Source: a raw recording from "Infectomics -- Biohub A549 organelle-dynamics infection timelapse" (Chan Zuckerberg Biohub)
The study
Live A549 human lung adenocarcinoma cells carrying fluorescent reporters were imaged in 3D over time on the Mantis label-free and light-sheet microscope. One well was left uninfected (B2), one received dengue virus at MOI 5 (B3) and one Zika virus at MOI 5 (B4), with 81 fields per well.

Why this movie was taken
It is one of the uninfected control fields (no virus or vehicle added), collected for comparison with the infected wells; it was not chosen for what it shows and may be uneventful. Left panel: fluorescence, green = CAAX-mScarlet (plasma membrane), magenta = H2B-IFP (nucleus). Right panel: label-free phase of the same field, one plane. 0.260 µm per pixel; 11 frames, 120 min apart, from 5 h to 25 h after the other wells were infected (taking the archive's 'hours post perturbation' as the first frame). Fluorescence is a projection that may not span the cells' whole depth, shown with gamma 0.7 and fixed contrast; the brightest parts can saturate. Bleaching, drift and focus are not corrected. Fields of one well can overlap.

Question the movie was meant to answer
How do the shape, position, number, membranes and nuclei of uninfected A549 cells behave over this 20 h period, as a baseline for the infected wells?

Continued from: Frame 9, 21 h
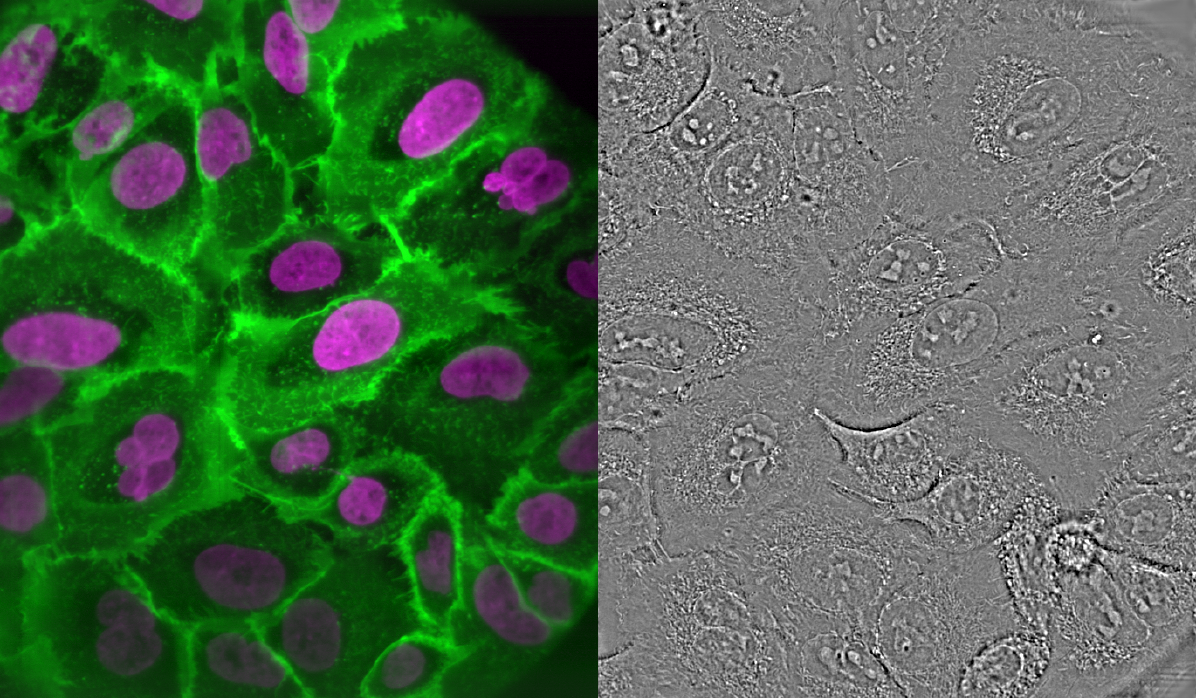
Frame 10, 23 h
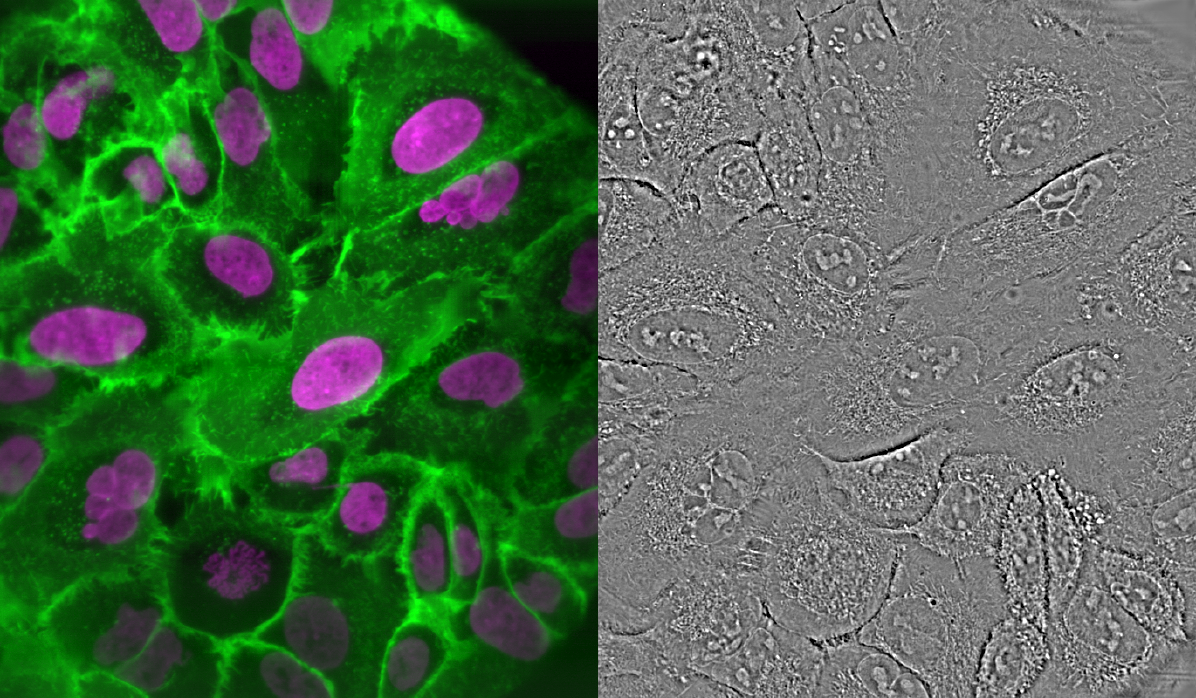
Division is now the main activity. A cell in the lower island has entered mitosis: its smooth interphase nucleus has become a rosette of condensed chromosomes, and phase no longer shows its nucleoli or nuclear outline. This looks like prometaphase, with the envelope broken down and spindle capture probably beginning. The cell has contracted toward a rounder outline but stays fringed with spikes, probably retraction fibres and neighbour contacts.

At the upper left, two small nuclei separated by a straight membrane seam occupy one larger nucleus's former place, probably daughters born between frames, though neighbour rearrangement is possible.

A slim cell with a clear nucleus now lies where I suggested a rounded cell, bleb or fragment; that body was probably a rounded cell with chromatin outside the projected depth. Four small-nucleus cells now stand where the right-hand pair stood at 15 h, and together they carry about the H2B of those two, so both members have probably divided, although entry is not excluded and the pairing is uncertain.

The bright-nucleus cell spreads a broad lamella toward the presumed sisters. The chromatin bridge still runs between their nuclei across a clear membrane seam, at least 14 hours after it first appeared.

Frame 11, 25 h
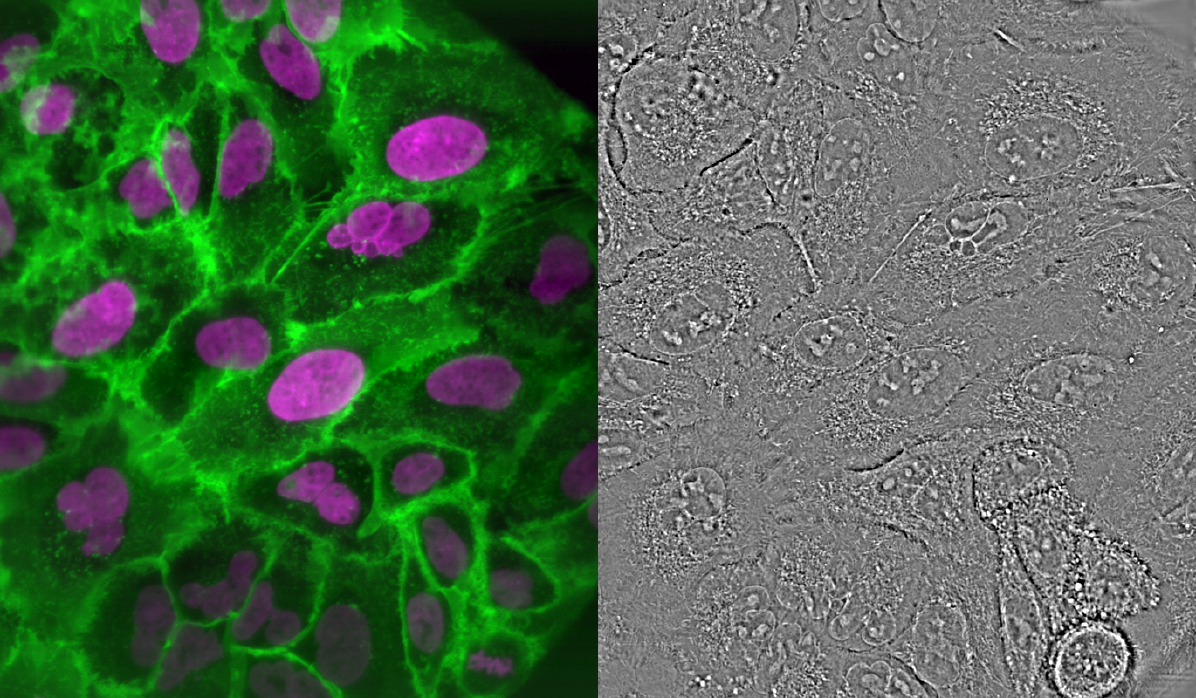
The presumed sisters have very probably merged into one binucleate cell. At 23 h a bright membrane seam separated them; now their two nuclei, one lobed and one round, touch inside a single outline with no CAAX seam between them, and their centres have closed from about 19 to 10 µm. The compact cell alongside has much dimmer chromatin, matching the slim cells rather than a sister, so it is probably one of those shifted over. Cleavage furrows can regress when a chromatin bridge is not resolved, leaving tetraploid cells [PMC8699595]; that fits a bridge seen from 9 to 23 h, although fusion by another route is possible.

Cells are still dividing as the sheet approaches confluence. Beside the slim cells, one cell is in metaphase: its H2B forms a short, edge-on plate inside a round, bright-rimmed body in phase, so its chromosomes are aligned but unseparated. The prometaphase cell has very probably finished mitosis, because a membrane seam now crosses its former place between two irregular nuclei with nearly equal H2B. Their lobes could be chromatin reforming in early G1 or imperfect segregation.

The upper-right multilobed cell has carried its nucleus about 26 µm into the central gap and helped close it. The upper-left pair keeps its seam while its nuclei enlarge, favouring daughters in G1. Migration, division and nuclear abnormality thus all belong to this uninfected baseline.

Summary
Uninfected A549 cells crawl on actin-driven protrusions, adhere where they meet, and divide, turning scattered cells into a nearly closed sheet. At 5 h, spread interphase cells and a four-nucleus island border open substrate. The four-armed central cell very probably divided between 7 and 9 h, and a cell above it probably did too. The central cell's daughters stayed linked by a thin H2B strand from 9 to 23 h, through stretching and squeezing, and at 25 h their two nuclei share one cell. By 11 h ruffled lobes entered the gap, and one cell migrated through it, probably blebbing at 15 h and respreading by 17 h. Thin lamellae, plain in phase but faint in CAAX, left one small pocket by 15 h. From 17 to 21 h, neighbours squeezed, stretched and exchanged places, while small gaps opened and closed. Further division followed: between 15 and 23 h the right-hand pair probably gave four cells, one cell was in prometaphase at 23 h and had two nuclei in its place by 25 h, when another was in metaphase. The lower island kept membrane seams, although its membership became harder to track.

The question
The movie answers it partly. Cells change from isolated, armed shapes (5 h) to broad, seam-bounded ones (21 and 25 h), with followed nuclei often moving 10–40 µm in two hours. Visible nuclei rise from 13 to about 35, counting those cut by the frame; a daily division cycle could not account for all of that, so cells must also have entered. Most nuclei stay smooth, but two strongly multilobed ones are present, one from 9 h and another fully in view from 19 h. Mitosis is direct at 23 and 25 h and otherwise inferred. No death is established. Two-hour gaps limit lineage tracking, limited projection depth makes H2B brightness unreliable, and one field cannot give rates or infection differences.

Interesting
1. A chromatin bridge apparently lasted at least 14 hours (9–23 h) and then its cells merged. The seam between them is lost at 25 h, and the separate compact cell alongside has chromatin too dim to be a sister, so I am fairly confident of a binucleate cell. Furrow regression around an unresolved bridge is a known outcome [PMC8699595], but whether the cytoplasm had ever been fully severed is unknown. Imaging H2B every five minutes, with full depth, a midbody marker and a bridge marker such as BAF or LAP2, would settle it, and the frequency matters before attributing binucleate cells to virus.

2. Multilobed nuclei with small chromatin bodies persist through migration (9–25 h). They probably reflect earlier mitotic errors, though lamin defects could produce them; I am confident of the shape, not the cause. Lamin staining, DNA content, centromere probes and backtracking would distinguish these, and their frequency matters before attributing such nuclei to virus.

3. One cell migrated roughly 56 µm in two hours, then showed bleb-like swellings (15 h) and apparently recovered. This could be a switch to contractile, bleb-associated motility; I am moderately sure, since identity rests on sparse frames. Faster imaging with myosin and caspase reporters, plus ROCK inhibition, would test it.

